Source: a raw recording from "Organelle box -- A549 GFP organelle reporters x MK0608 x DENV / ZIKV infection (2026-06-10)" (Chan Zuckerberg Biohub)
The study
Live A549 human lung adenocarcinoma cells carry one GFP organelle marker and one mCherry virus reporter. Wells combine MK-0608, a chemical inhibitor of viral genome replication, or its solvent DMSO with no infection or with the virus matching the reporter.

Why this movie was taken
It is one of 16 fields with this marker for Zika virus plus 30 µM MK-0608 (well D5), collected for comparison with infected DMSO and uninfected wells; fields may overlap and are not independent replicates. Top left: GFP-TOMM20 (mitochondrial outer membrane), a maximum projection that may not span the cells' whole depth. Top right: label-free phase, one plane. Bottom left: mCherry pAL17, a ZIKV translocation sensor; from general knowledge, such sensors are anchored in the endoplasmic reticulum and move to the nucleus when cut by the viral protease. Bottom right: merge, GFP green, mCherry magenta. Spinning-disk confocal, 0.352 µm per pixel; four frames at 0, 6, 12 and 18 h after the first, filming having begun a few hours after virus addition; dose not given. Display gamma 0.7, fixed contrast, possible saturation; no bleaching, drift or focus correction. Cells can move, divide or detach unseen between frames.

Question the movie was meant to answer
Do the mitochondria, the sensor's distribution and the cells change over 18 h with virus and drug present, and if so how?

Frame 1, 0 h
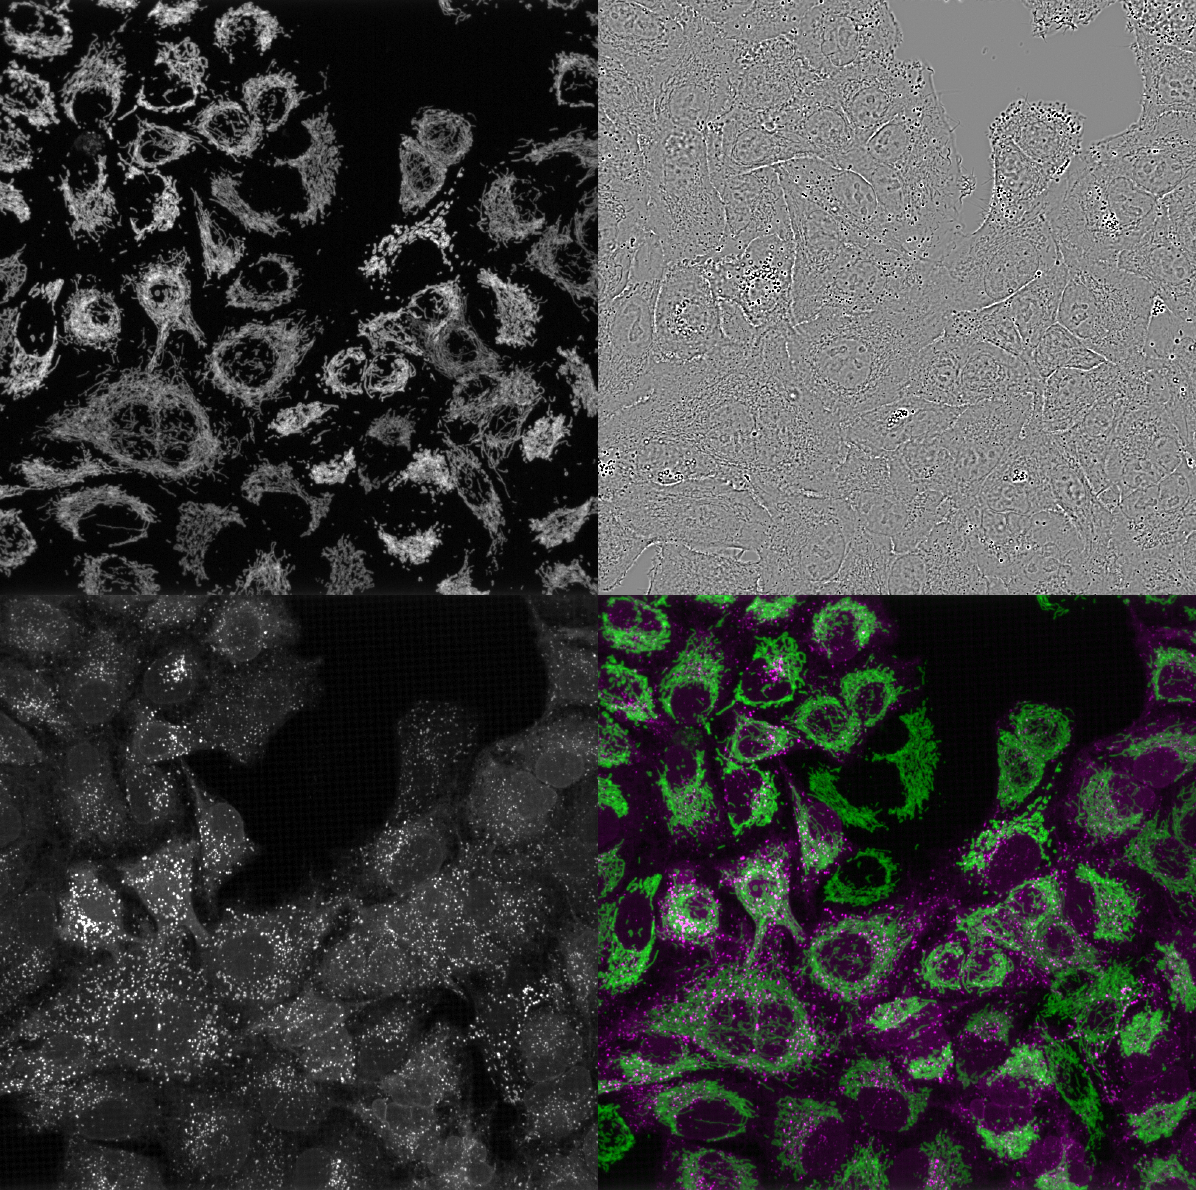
These A549 cells form a nearly continuous epithelial sheet, with a cell-free gap on one side. Mitochondria supply ATP and carry innate immune signalling while continually fusing and dividing; TOMM20 outlines their outer membrane. Zika replicates on ER membranes, where its polyprotein is cut partly by the NS2B-NS3 protease. Cutting the sensor should free mCherry to enter the nucleus. MK-0608, a nucleoside analogue, should stop the viral polymerase copying the genome, but not entry or the first translation of incoming RNA, so the test is whether too little protease accumulates to move the sensor or disturb the mitochondria.

At this start, a few hours after virus addition, most cells look healthy: they are flat and spread, with long mitochondrial tubules woven around the nucleus. Mitochondrial form already varies, with short, swollen pieces in one cell beside the gap and compact clusters in several others, which could reflect stress or ordinary heterogeneity. The sensor is diffuse with many cytoplasmic puncta, perhaps aggregates or lysosomal mCherry; nuclei are dim, with no strong nuclear accumulation. Sensor level varies widely, and some cells with clear mitochondria near the gap show almost none, so they cannot report protease. Infection cannot be judged yet in any cell.

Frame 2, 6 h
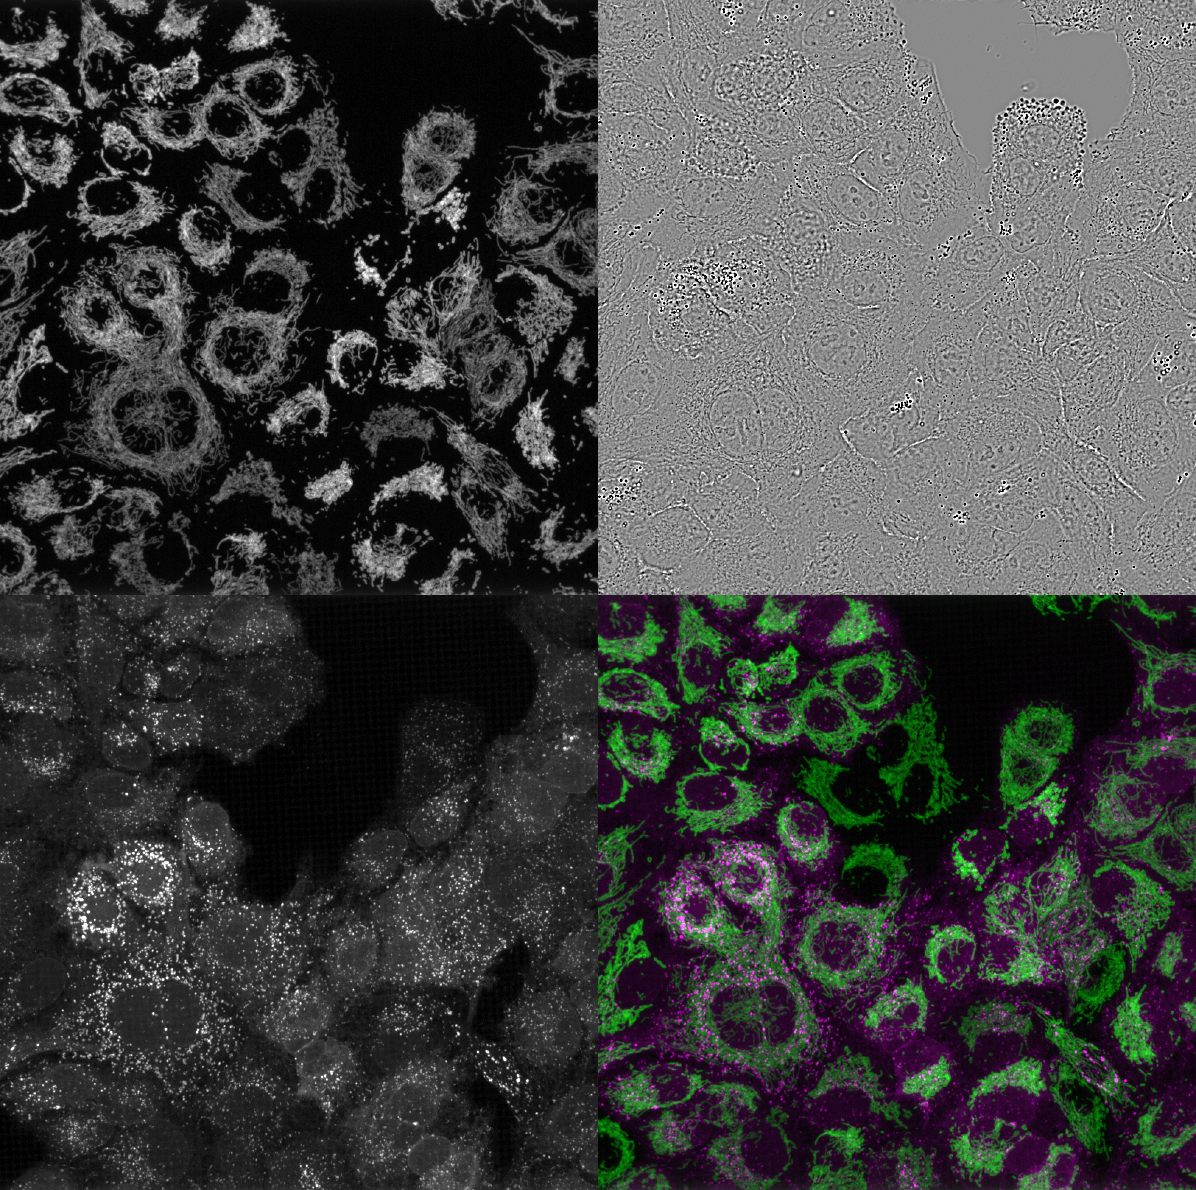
Six hours on, the cells remain an attached, growing sheet whose mitochondria are still mostly long tubules, with no spread of fragmentation and no obvious cell loss. The edge cells have begun to close the gap, which is about 15% smaller. The large binucleate cell has drawn its network and sensor puncta into a tighter ring around its nuclei, probably through microtubule-based transport as its shape changed.

Two divisions have probably happened unseen. Beside the gap, the cell with short, swollen mitochondria has been replaced by two smaller cells with the same morphology, so that state is compatible with proliferation and need not mean dying. In the upper part of the sheet, a cell with one nucleus and one clump of sensor puncta has become two small, tightly apposed cells, each with its own nucleus and share of puncta. Migration cannot be excluded for either pair.

The sensor has not clearly moved into any nucleus. The two neighbouring cells with the densest perinuclear puncta already carried them at the start, and their nuclear signal has not risen, so this looks like vesicular or aggregated mCherry rather than protease release; similar puncta occur in uninfected wells. In one infected field given only solvent, about ten nuclei are already bright by this time, so low protease under MK-0608 fits, although any single cell here may be uninfected.

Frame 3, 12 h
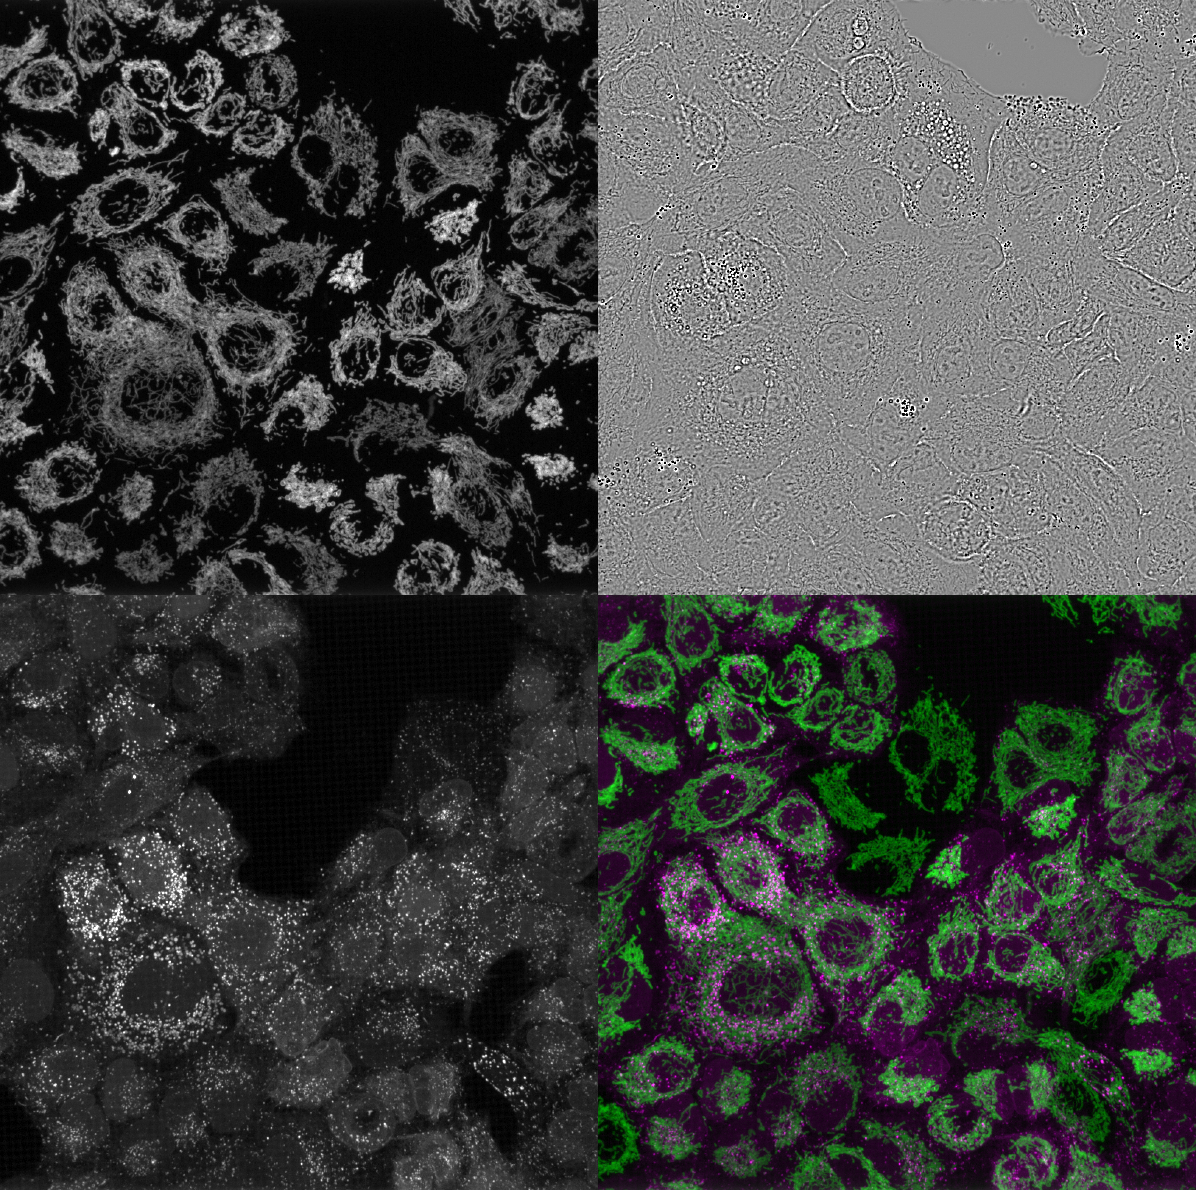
The sheet is still behaving like a living, dividing epithelium. Three cells appear caught in mitosis: their condensed chromosomes exclude the sensor as a dark bar or disc, mitochondria are pushed to the cell periphery, and two of the three have rounded up in phase. Near the right side, two compact mitochondrial networks and two nuclei now lie where one elongated network lay, probably another division. Edge cells have spread further and the gap is about half its starting area. Most mitochondria remain long tubules. The two cells with short, swollen mitochondria are still attached but their fragments have gathered into tight clumps; such clumps also occur in uninfected wells.

One cell near the gap, with two nuclei, has filled with vacuole-like bodies in phase, perhaps a stress or endolysosomal response, yet its mitochondrial network is not collapsed. It carries almost no sensor, so this cannot be tied to viral protease.

Sensor puncta still ring the large binucleate cell's dark nuclear region. A few other nuclei form faint discs; one mid-sheet is about a third brighter than its surroundings, too little to separate from thickness or basal signal. No strong nuclear shift is evident, whereas in an infected solvent-treated field about 40 nuclei are strongly bright by now. That difference fits blocked replication under MK-0608, if the two wells received equal virus.

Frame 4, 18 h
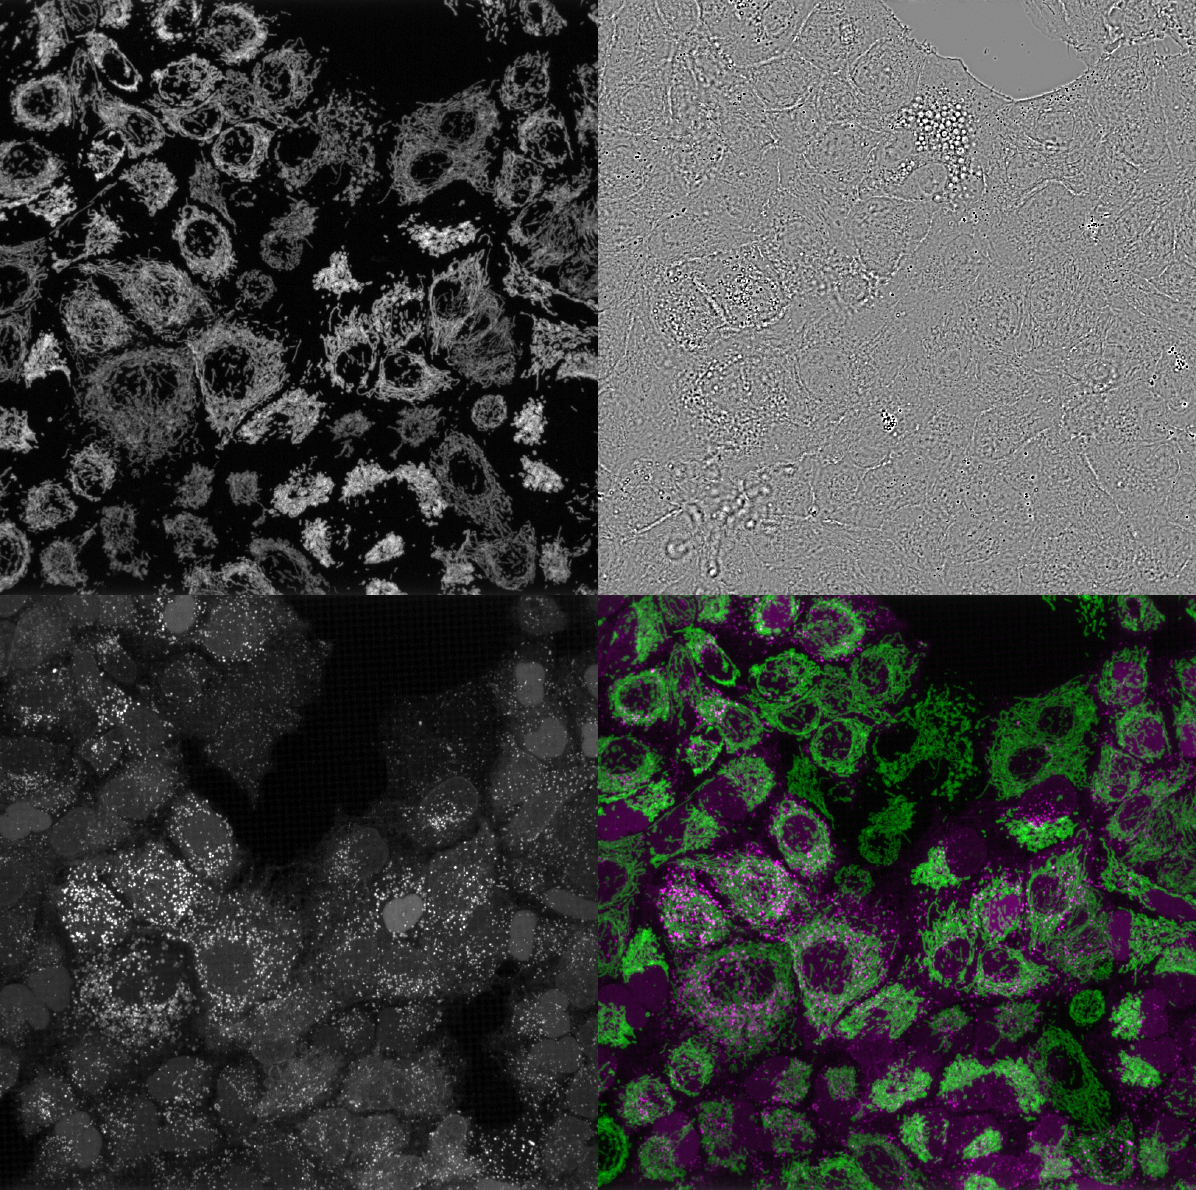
The sensor has now moved into nuclei in a minority of cells. About eight nuclei, most near the right edge with others mid-sheet and at the top and left edges, stand out as smooth discs roughly 1.6 to 3 times brighter than their cytoplasm. The mid-sheet nucleus was faintly raised at 12 h and has since nearly doubled while its cytoplasm dimmed, as expected if cleaved mCherry is drawn into the nucleus; that faint disc was probably early signal. Uninfected fields, with or without drug, show no comparable nuclei at this time, so viral protease is the likely cause, rather than basal cleavage or thickness. An infected solvent-treated field has over 40 such nuclei, and more strongly bright, starting at 6 h. MK-0608 therefore seems to delay and reduce protease activity without abolishing it, perhaps through incomplete polymerase inhibition. Most nuclei here remain dim, including the large binucleate cell's.

Mitochondria do not collapse with this shift: the mid-sheet cell has shorter, looser pieces but keeps its network. Long tubules persist elsewhere. Compact clusters are commoner low in the sheet, in small cells that probably come from recent divisions; uninfected, crowded sheets carry similar clusters, so they need not be viral.

The vacuolated cell has worsened: its bodies are more numerous and somewhat larger, and its mitochondria are now short pieces between them, suggesting progressive stress. Nearly sensor-free, it cannot report protease. Out-of-focus, bleb-like bodies over the lower sheet may be a dying cell or floating debris; the cells beneath keep their mitochondria.

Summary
Zika genomes are translated at the ER, where NS2B-NS3 protease should cut the sensor and release mCherry into nuclei. MK-0608 should block genome copying, limiting new protease. At 0 h the A549 sheet carried mostly long mitochondrial tubules, with compact or swollen forms in some cells, and the sensor was cytoplasmic and punctate. At 6 h the cells stayed attached, the gap had begun to close, and two likely divisions had occurred, one producing two cells with short, swollen mitochondria. By 12 h the gap had halved, three cells appeared to be in mitosis, and one nearly sensor-free cell was vacuolated; nuclear discs were faint. By 18 h about eight nuclei were clearly brighter than their cytoplasm, while most stayed dim. Long tubules persisted in many cells, although compact clusters became commoner low in the sheet, and the vacuolated cell's mitochondria had shortened into pieces. Uninfected fields showed no such bright nuclei and an infected solvent-treated field showed many more and earlier, so viral protease is the likely cause of the late shift.

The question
The sensor's distribution changes late: no strong nuclear shift through 12 h, then distinct accumulation in a minority at 18 h. Compared with one infected DMSO field (about 10 bright nuclei at 6 h, 40 at 12 h and over 40 at 18 h), this is later, rarer and weaker; two other fields of the same drug well also show only about 7 to 11 at 18 h. Uninfected fields, with and without drug, show none at 18 h. The drug thus appears to delay and reduce protease activity, not abolish it. In other work a similar sensor in A549 cells first moved about 9.5 h after infection and never in mock cultures (PMC5850402). Mitochondria change only locally, by compaction low in the sheet and fragmentation in the vacuolated cell, without general collapse. The infected DMSO field shows widespread short fragments at 18 h, but uninfected sheets also contain compact and swollen forms, so mitochondrial shape alone cannot identify infected cells. The cells divide, spread and shrink the gap by nearly 60%; out-of-focus blebs at 18 h could mark one death. One or a few fields per well, with dose unknown and no replicate wells, cannot fix the size of the drug's effect, or tell incomplete inhibition from translated incoming RNA.

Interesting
Short, swollen mitochondria appear in one cell at 0 h and in two at 6 h, then as tight clumps at 12 and 18 h. Daughters may inherit a stable fission-prone or stressed state. Persistence is fairly certain, lineage only moderately. Similar cells in uninfected wells argue against a viral cause. Film every few minutes with a membrane-potential dye, and test DRP1 inhibition.

The vacuoles multiply between 12 and 18 h while mitochondria fragment. Zika can cause ER-derived, paraptosis-like vacuolation in other cells (PMC7508361), but endolysosomal swelling or drug stress is possible, and an uninfected solvent-treated field has a milder vacuolated cell at 18 h. The change is clear, its cause unknown. Stain for ER, LAMP1 and viral protein, and count such cells in every well.

Dense granules in phase, probably lipid droplets, fill the gap-edge cell at 0 and 6 h (about 30), are fewer at 12 h and nearly gone by 18 h as it spreads. It may be burning stored fat, or redistributing granules out of the single focal plane. Confidence is low to moderate. Use a droplet dye in z-stacks, and block lipolysis or fatty-acid import into mitochondria.

